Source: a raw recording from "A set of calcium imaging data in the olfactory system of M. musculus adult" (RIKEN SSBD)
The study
In vivo two-photon GCaMP imaging of the adult mouse olfactory system (sensory neuron cell bodies, their axon terminals in glomeruli, and mitral/tufted cells), comparing activity during nasal airflow and during odors at several dilutions.

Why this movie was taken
It is one recording of many in that collection, not chosen for what it shows. A living, tracheotomized mouse has GCaMP3 (brighter when calcium rises) in mitral/tufted cells; that these are dendrites in glomeruli is inferred. Odor: anisol 1:100 (dilution inferred from the file name). Artificial sniffing, one cycle per 0.6 s (inferred). Stimulus times are not recorded; onset near 55 s is inferred from other sampled trials of the series, and the end is unknown. Both panels show the same 509 x 509 µm field, 1.99 µm per pixel. Left: fluorescence in gray, lightly smoothed. Right: dF/F against the mean of 48-53 s, 4 µm blur: black no change, red +30%, yellow +80%, white +150% or more, blue -25%, cyan -50%. 88 frames, 0.429 s apart, 3-frame running mean, covering 39.9-77.3 s of an 81 s recording. No motion or bleaching correction; detector offset not subtracted. Single sniffs cannot be resolved; fast flicker or banding may be aliasing.

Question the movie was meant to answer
Does mitral/tufted cell fluorescence change around the odor period, and if so where, when and in which direction?

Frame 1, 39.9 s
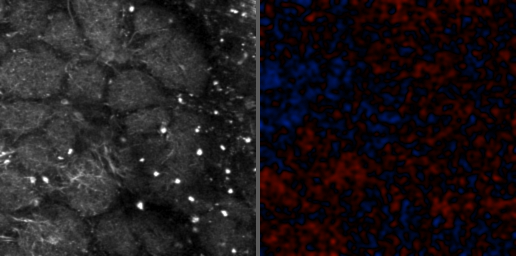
This is the glomerular layer of the olfactory bulb, where sensory neurons expressing the same odorant receptor converge on shared glomeruli and release glutamate onto mitral and tufted cells. GCaMP3 in those output cells probably reports calcium in their apical dendritic tufts here: the labelled neuropil forms closely packed rounded territories, roughly 60-130 µm across, and some contain fine branching processes. The dim seams between them probably hold periglomerular cells and other elements without the sensor. From other work, these interneurons, with short-axon cells, inhibit the tufts and sensory terminals, so an odor can excite some glomeruli and suppress others. Nasal airflow alone can also drive sensory neurons, some of which are mechanosensitive, so the pre-odor state need not be silent. The experiment asks how anisol alters that activity.

About 15 s before the inferred odor onset, the tufts sit close to their 48-53 s reference level. One group of neighbouring glomeruli is about 3% below it, while patches elsewhere are slightly above. A low patch this broad suggests a local difference in ongoing activity, perhaps airflow-driven, though one frame cannot show how long it lasts, and drift or small focus shifts could contribute; the finer speckle is mostly noise. The compact bright spots barely depart from reference, so they show no activity here; their identity is uncertain.

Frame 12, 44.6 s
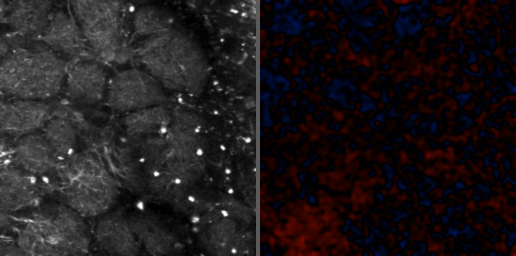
The mitral/tufted tufts are fluctuating glomerulus by glomerulus before the inferred odor onset, so this activity is not odor-evoked. The glomerulus with prominent branching processes drops about 6% below reference near 42.5 s, across its whole profile, then returns to reference by 43.8 s. Its neighbours do not follow, which argues against a focus shift or bleaching and suggests that tufts sharing one receptor's input change together. A dip below reference implies ongoing calcium activity to lose, probably through a brief lull in airflow-driven or spontaneous input, or local inhibition; aliased sniff-locked activity could also contribute. By 44.6 s, tufts in an adjacent territory along the field's edge are raised by about 7%, while a few distant glomeruli are slightly low.

The earlier low group had faded within about a second, so it too was a brief fluctuation. These fluctuations set the background that any odor response must exceed.

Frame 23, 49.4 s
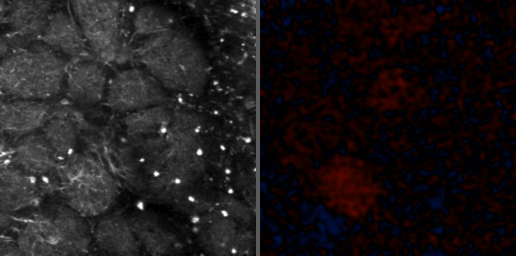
The mitral/tufted tufts of the glomerulus with prominent branching processes now brighten together by about 7%, some 5 s before the inferred odor onset, so this is probably a spontaneous or airflow-driven burst. Part of that glomerulus was still slightly low at 48.5 s; by 49.4 s nearly its whole profile is up, stopping close to its border. That spread fits shared receptor input, and in other work gap junctions and glutamate spillover also synchronise sister tufts. One more distant glomerulus rises weakly at the same time.

The adjacent edge glomerulus, raised at 44.6 s, faded over about 3 s and is now partly below reference. Lateral inhibition from the active neighbour could explain this, but the dip is faint and proves little.

This rise falls inside the 48-53 s reference window, but that glomerulus averaged within 1% of reference over the preceding 8 s, so the burst inflates its baseline very little and its 42.5 s dip remains a real loss of activity.

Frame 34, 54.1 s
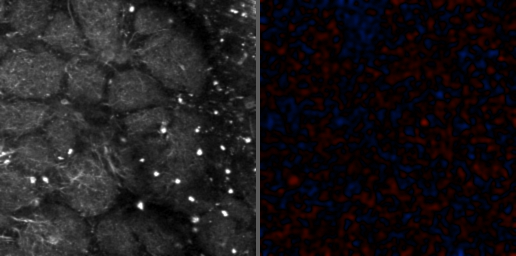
The mitral/tufted tufts keep fluctuating weakly, with no odor response about 1 s before the inferred onset. The burst in the glomerulus with branching processes was brief: its tufts were back near reference by 50.2 s. The same glomerulus then dips twice across its profile, by about 5% at 51.5 s and 4% at 53.2 s, recovering to reference after each.

These dips are about 1.7 s apart. Sniffs every 0.6 s sampled every 0.429 s alias to a roughly 1.5 s rhythm, so they probably reflect airflow-locked activity in this glomerulus rather than genuinely slow swings. The adjacent edge glomerulus is raised at 50.2 s, low at 51.1 s and raised again at 53.2 s, sometimes opposite to its neighbour, but over the whole pre-odor period the two show no consistent opposition. That gives lateral inhibition between them little support. The faint dip spanning many glomeruli near 52 s, only about 1% overall, fits aliasing or a shared lull in input. An odor response should be larger or more sustained.

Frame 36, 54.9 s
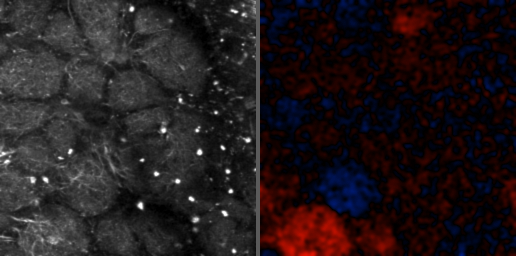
The anisol response is probably starting: mitral/tufted tufts now diverge glomerulus by glomerulus, close to the inferred onset. A large glomerulus at the field's edge, bordering the one with branching processes, goes from barely raised at 54.5 s to about +16% at 54.9 s across its visible profile, more than twice any pre-odor fluctuation there. Two of its neighbours rise more weakly. In a repeat trial of this field the same three are among the strongest risers at this moment, which supports odor drive. Their lead may not be biological, however: they lie in the rows probably scanned last, and one frame takes 0.43 s. A small, distant glomerulus, already up at 54.5 s, strengthens slightly.

Meanwhile the tufts of the branching glomerulus fall about 6% below reference across the profile. Opposite changes meeting at a glomerular border argue against motion or focus drift. But this dip is no deeper than the one at 42.5 s and follows those at 51.5 and 53.2 s at the same spacing, so it probably continues the sniff-locked rhythm rather than marking odor-evoked inhibition. Persistence would separate the two.

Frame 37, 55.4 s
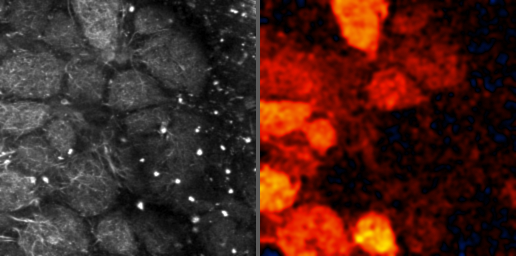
The anisol response now clearly starts: within one frame interval, mitral/tufted tufts in several separate glomeruli jump together, far beyond the earlier fluctuations. Five reach roughly +40 to +65%, filling their profiles up to their borders, while others rise more weakly. The edge glomerulus that led at 54.9 s and its two neighbours are all still climbing, so their earlier rise was the leading edge of this response. This patchwork probably reflects graded binding of a fairly concentrated odor to different receptors, with glutamate from sensory terminals depolarising the tufts and calcium entering through NMDA receptors and voltage-gated channels. The 3-frame averaging blurs the true onset, and sequential scanning can shift apparent timing between glomeruli by up to one frame. The fainter haze between glomeruli could be scattered or out-of-focus light.

The branching glomerulus returns to about reference while its neighbours fire, so its 54.9 s dip did not persist and was probably an ongoing fluctuation; scattered light from those neighbours might hide a small loss. The small distant glomerulus, up since 54.5 s, keeps rising modestly. Tufts on the side rich in compact bright spots remain largely unresponsive.

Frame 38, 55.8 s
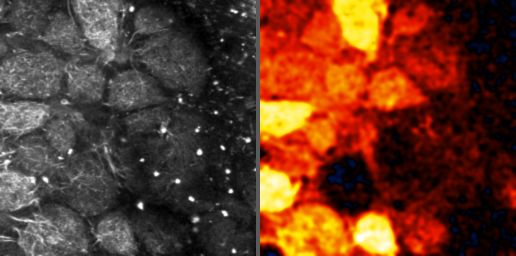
The anisol response is still growing and recruiting glomeruli with different delays. Mitral/tufted tufts in the strongest responders climb to roughly +90 to +130%, while several that were near reference or only faintly raised at 55.4 s reach about +25 to +50%. The small glomerulus beside an edge responder rises only from about +45% to +57% while its neighbour more than doubles, so it may be levelling off early. Weaker receptor binding or slower polysynaptic excitation through external tufted cells could delay the late group. Part of the climb is frame averaging and GCaMP3's slow rise.

The branching glomerulus stays near reference, with only a small part of its profile slightly low, although excited glomeruli surround it. Its tufts are therefore clearly excluded from the excitation, but suppression is not yet established. Scattered light from the neighbours, which raises unresponsive tissue nearby by several percent, could hide a modest loss. Fibres beside it brighten, perhaps dendrites serving other glomeruli. Tufts on the spot-rich side rise only weakly, and haze may account for much of that.

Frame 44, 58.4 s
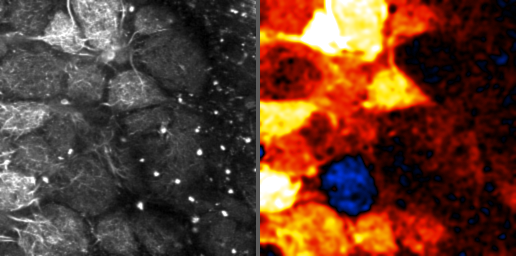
The anisol response now splits into sustained, transient and suppressed glomeruli. Mitral/tufted tufts in the strongest edge responders stay high, and the glomerulus beside one of them climbs from about +40% to roughly +150% by 57 s and holds. That late recruit ends among the strongest, so weak receptor binding, which I offered for late onset, explains it poorly.

Others collapse while these persist. The glomerulus just below the branching one, among the very strongest at about +150% from 56.2 to 56.7 s, falls to about +55-60% by 58.4 s, and a central one drops from about +115% to +43%. Two large, modest responders lose most of their rise. Because neighbours stay active, simple odor loss is unlikely; adaptation of particular sensory neurons, or delayed inhibition of tufts or terminals, could shorten these responses.

The branching glomerulus falls below reference from about 57 s and reaches about -10% by 58.4 s, deeper and longer than its earlier dips. This supports odor-evoked suppression of ongoing activity, trailing the excitation by 1-2 s, although scattered light may have hidden an earlier start. Reduced sensory drive, through receptor antagonism or terminal inhibition, is at least as plausible as lateral inhibition of the tufts: in other mouse work, suppressed mitral/tufted calcium was nearly always matched by suppressed glutamate input (PMC8059884).

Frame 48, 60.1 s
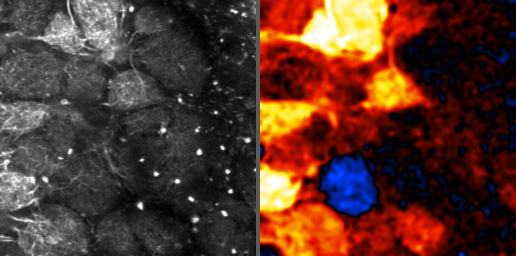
The mitral/tufted tufts of the branching glomerulus are being suppressed further even as excitation around them eases. The loss deepens from about -10% at 58.4 s to about -18% by 60.1 s and becomes more uniform across the profile. Suppression lasting several seconds and stopping at the border fits sister tufts sharing one input, whether that input is lost through receptor antagonism or terminal inhibition, or opposed by local inhibition. Less scattered light from fading neighbours could account for part of the deepening.

The excited tufts keep diverging. The strong but transient responder just below the suppressed glomerulus, near +150% at its peak, falls on from about +60% to +20%, while the one beside it holds near +30%. A small central glomerulus, also transient, fades from about +43% to +14%, but most of the strongest responders decline only slightly. Odor drive therefore probably continues, with adaptation or local inhibition cutting short particular responses, including one of the largest, rather than trimming only weak ones. Beside the suppressed glomerulus, faint dips toward the spot-rich side remain close to noise.

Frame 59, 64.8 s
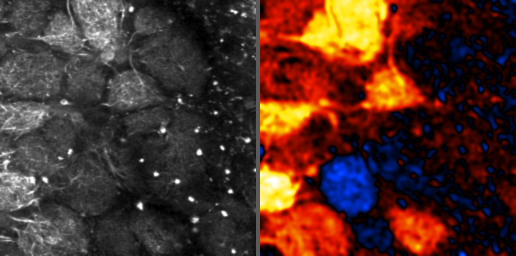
The odor response is now in a slow phase in which weak suppression spreads to more glomeruli while most strong excitation fades gradually. The edge responders lose only a tenth to a third of their rise, and the late recruit beside one of them falls further, from about +130% to +77%. The tufts of the transient responder below the branching glomerulus lose their remaining +20%, pass through reference near 62 s and settle about 4% below it. Its adjacent glomerulus meanwhile climbs from about +28% to +40%, which argues against simple odor loss, bleaching or a shared focus drift. A very strong response giving way to an undershoot suggests sensory adaptation that leaves the neurons less responsive to airflow, or inhibition that builds slowly and outlasts the tufts' drive.

The branching glomerulus holds near -15 to -19% without deepening, so whatever reduces its activity has probably reached a balance with its ongoing input. Beside it, toward the spot-rich side, tufts stay a few percent below reference from about 61 s. The dips I called close to noise were therefore probably the start of weak suppression, although less scattered light or slow drift could contribute.

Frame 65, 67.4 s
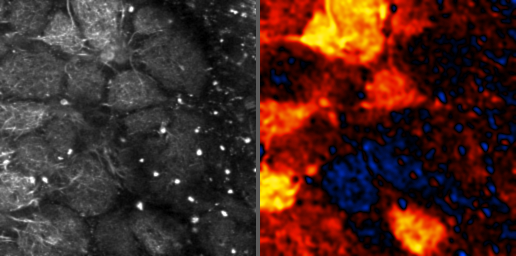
The odor drive is probably ending: after almost no change to 66.6 s, excitation and suppression begin to collapse together. By 67.4 s the mitral/tufted tufts of the edge responder beside the branching glomerulus fall from about +105% to +70%, the largest responder from about +88% to +58%, and several others lose roughly 40-50% of their rise. The tufts of the branching glomerulus recover from about -15% to -6%, already halfway by 67.0 s, when that edge responder has barely fallen. Fading neighbours would scatter less light into it, so this recovery is probably real. It fits returning sensory drive as receptor antagonism ends, or release from odor-recruited inhibition. Frame averaging blurs the order, and GCaMP3's slow decay delays the falls more than the rises.

One glomerulus opposes the trend: the late riser on the far side of the transient responder climbs from about +41% to +58%. Disinhibition could produce such an off-response. The largest responder's smaller neighbour is the other exception, holding near +70-76%, perhaps because odor lingers at a sensitive receptor. Weak suppression toward the spot-rich side persists, so lost scattered light or drift may contribute more there than I suggested.

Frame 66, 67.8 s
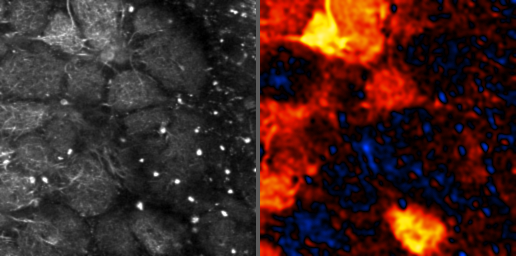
The odor drive is probably being withdrawn, and the glomeruli now disengage at different rates. The mitral/tufted tufts of the edge responder beside the branching glomerulus fall further, from about +70% to +40%, while the branching glomerulus recovers to a patchy state within a few percent of reference. Its recovery alongside that neighbour's decline fits release from odor-recruited inhibition, though ending receptor antagonism would look similar.

The large glomerulus below them swings from about +17% to slightly below reference across much of its profile. This undershoot could reflect lingering inhibition or weaker airflow drive after sensory adaptation, but a spontaneous fluctuation is possible. Fibres beside the branching glomerulus fall further, to about -22%, as it recovers, so they probably belong to differently driven cells.

The late riser brightens to about +70%, supporting an off-response. The largest responder keeps falling while its smaller neighbour rises slightly, from about +76% to +84%. Lingering odor could prolong that neighbour's activity but would not raise it, so an off-response, perhaps from lifted inhibition, fits better.

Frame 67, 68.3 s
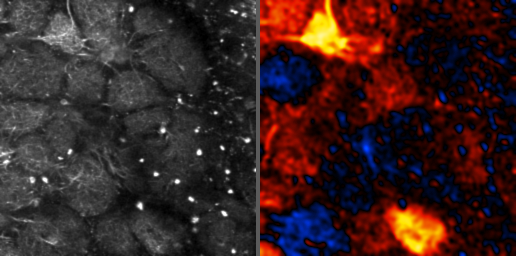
The odor response is collapsing in most mitral/tufted tufts, while two separate glomeruli swing into a clear undershoot. Tufts of the edge responder beside the branching glomerulus drop from about +40% to +19%, and the largest responder falls to a similar level. The large glomerulus below deepens to around -10% across nearly its whole profile, and a distant edge glomerulus dips to about -9%.

Because these dips grow as nearby excitation fades, inhibition driven moment by moment by active neighbours explains them poorly. Slow inhibition that outlasts the odor, or adapted sensory neurons responding less to airflow, fits better. A repeat trial of this field shows both undershoots at the same moment, which makes the spontaneous fluctuation I allowed unlikely.

The branching glomerulus stays patchy near reference, so its release is nearly complete. The late riser holds without climbing, and the largest responder's smaller neighbour remains near +84%, so decay differs strongly between glomeruli.

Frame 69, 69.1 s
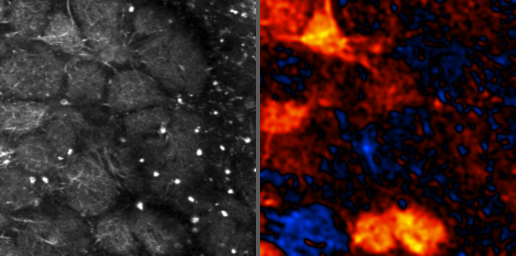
Some mitral/tufted tufts now fire after most odor excitation has collapsed, so the end of odor drive is probably unmasking off-responses. The glomerulus between the undershooting one and the late riser climbs from about +13% through +33% to +50%, filling its profile. It is the strong transient responder that peaked near +150% early in the odor and then sank slightly below reference, so its second rise fits rebound as inhibition lifts, or sensory neurons recovering their airflow drive. A separate edge glomerulus, which had fallen from +65% to about +13-18% as the odor response collapsed, strengthens to about +31-36%, mainly by 69.1 s. Both rises recur at the same time in a repeat trial, so a spontaneous burst is unlikely.

The large glomerulus holds near -12% while its neighbour rises, which argues against a shared focus drift and fits lingering inhibition or sensory adaptation. The distant edge glomerulus instead returns almost to reference. Its dip also recurs in the repeat, so it is probably odor-locked but much shorter, and the two undershoots need not share a cause. The largest responder's small neighbour finally fades, from about +84% to +53%, so its activity was prolonged rather than permanent.

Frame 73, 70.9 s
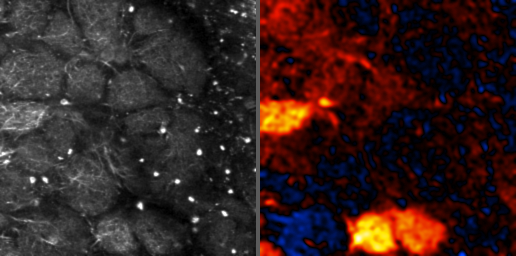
Off-responses are strengthening in some mitral/tufted tufts while leftover odor excitation drains away. The edge glomerulus that began rising earlier climbs steadily from about +31% to +55%. A compact body just beyond its border brightens in step, from about +27% to +70%, and a short curved process next to it reappears from about 70 s. Both were active with this glomerulus during the odor and fell with it near 68.3 s, so they follow it through both phases. At roughly 15 by 11 µm with a tapering pole, the body is probably the soma of an external tufted cell, perhaps sending its dendrite into this glomerulus. External tufted cells burst intrinsically in other work, and some cells bordering glomeruli respond to odor offset (PMC3578271), so rebound after inhibition, or airflow-driven input, could drive both.

The adjoining off-responders separate: the former transient responder climbs to about +84% as the late riser falls from about +59% to +46%. Lateral inhibition or different intrinsic timing could explain this. The largest responder's small neighbour drops to about +14%, so its prolonged activity is ending. The low fibres beside the branching glomerulus return nearly to reference, while the large glomerulus stays suppressed, easing from about -12% to -7%.

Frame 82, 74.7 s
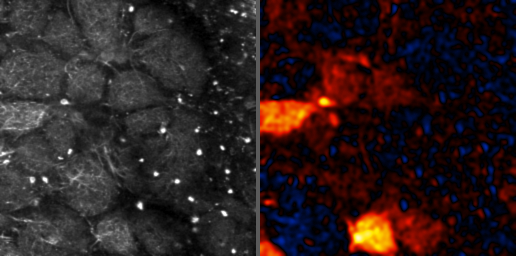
The off-responses have settled into a sustained phase in a few mitral/tufted tufts, while residual excitation elsewhere drains away. The edge glomerulus stops climbing and hovers near +45-55%, and the former transient responder peaks near +89% at 72.1 s and eases to about +74%. Activity lasting several seconds is far longer than the sub-second burst at 49.4 s, so a brief spontaneous burst is unlikely; rebound excitation or renewed airflow drive still fits.

The late riser keeps falling, from about +46% to +16%, although its active neighbour grows little stronger and then weakens. Its own input or excitability is therefore probably fading, and lateral inhibition is not required. The putative external tufted soma reaches about +75-85%, consistent with sustained firing. The curved process shortens to an oval patch, so it may be a second, dim soma or a dendrite segment.

The suppressed large glomerulus recovers to a patchy -4% or so, as expected if slow inhibition or sensory adaptation is wearing off. Of two weakly raised central glomeruli, one holds near +9% while the other, which responded transiently to the odor, creeps up to about +13%.

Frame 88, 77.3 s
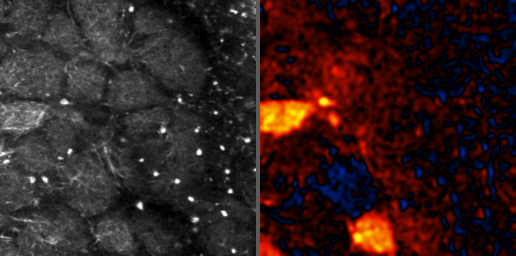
The two sustained off-responses now part ways, while the branching glomerulus returns to its unstable, pre-odor style of activity. The mitral/tufted tufts of the edge glomerulus edge up to about +60%, and the putative external tufted soma, near +90%, and the oval patch beside it stay active with them. This fits shared drive but does not prove that the soma serves this glomerulus. The former transient responder instead drains steadily to about +55-60%, and its neighbour, the late riser, falls to about +13%. Local differences in rebound or airflow-driven input therefore probably set each duration.

The large undershooting glomerulus returns roughly to reference, so its post-odor depression lasted about 8 s, consistent with slow inhibition or sensory adaptation wearing off.

The branching glomerulus, about 3% above reference at 76.9 s, drops to about -4% across most of its profile by 77.3 s, while fibres beside it brighten slightly. This matches its dips at 42.5, 51.5 and 53.2 s in size, so a lull in ongoing input or aliased sniffing is likely. Its neighbour's decline argues against stronger inhibition from that source. Its odor-period suppression remains distinct because it was several times deeper and lasted about 10 s; the movie ends before this dip's duration can be judged.

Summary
Each olfactory bulb glomerulus pools axons carrying one odorant receptor. GCaMP3 reports calcium in the mitral/tufted dendrites there, while local interneurons can inhibit tufts and sensory terminals. From 39.9 to 54.5 s, tufts fluctuated by a few percent, sometimes as whole glomeruli, probably from airflow-driven or spontaneous input. Near 54.9 s one edge glomerulus and two neighbours began to rise, and by 55.4 s several separate glomeruli jumped together. The strongest reached +130-150% within a few seconds. One of these, and a central glomerulus, then collapsed within seconds, while a late recruit ended among the strongest. The branching glomerulus stayed near reference until about 57 s, then fell to about -15 to -19% until about 67 s, fitting reduced sensory drive or odor-recruited inhibition. From 67.0-68.3 s most excitation collapsed as this suppression lifted, so odor drive probably ended then. Two glomeruli undershot by about 10%. The late riser and then the strong transient responder beside it became active in turn. An edge glomerulus excited during the odor reactivated, and was still near +60% at 77.3 s.

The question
Largely yes. Mitral/tufted fluorescence clearly changes around the odor period, and the direction depends on the glomerulus. Scattered glomeruli, strongest away from the spot-rich side, rise from 54.9-55.4 s, and many remain high until about 67 s. The branching glomerulus falls from about 57 s, its border preserved among excited neighbours, which argues against bleaching or focus drift. By 68.3 s most excitation has faded and two glomeruli lie below reference; late activity continues at 77.3 s. A second trial of the same field repeats the onset, the suppression, both undershoots and the late activity at the same times, so these are stimulus-locked rather than spontaneous. At 54.9 s the earliest rises lie in the rows probably scanned last, so they do not show which glomerulus responds first. Without stimulus times or a clean-air control, exact latency, offset and strict odor causation remain unproven. Weak dips on the spot-rich side are uncertain.

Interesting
1. The branching glomerulus stays suppressed for about 10 s, then is half recovered at 67.0 s, before its strong neighbour has visibly declined. I am confident of the suppression, not of lateral inhibition: in other mouse work suppressed mitral/tufted calcium was nearly always matched by reduced glutamate input (PMC8059884). Imaging its sensory terminals would test for lost input or antagonism; local GABA receptor block should reduce inhibition, with GABA-B block addressing presynaptic effects.

2. The edge glomerulus responds during odor, falls to about +15% by 68.3 s, then reactivates for several seconds. A roughly 15 µm body beside it follows both phases. This could be a two-phase response shared with an external tufted cell. The reactivation is clear and recurs in the repeat; cell identity and connection are guesses. Odor-duration series would show whether it follows offset, and dye-filling or patching the cell would trace its dendrite.

3. One of the strongest responders, next to the branching glomerulus, falls from about +150% to slightly below reference within 6 s, then fires again to about +89% after the others collapse. The large edge glomerulus nearby instead switches from excitation to about -12% and recovers over about 8 s. Both recur in the repeat. Slow inhibition or receptor adaptation could explain them. Stopping airflow after odor, while imaging terminals and tufts, would help separate them.

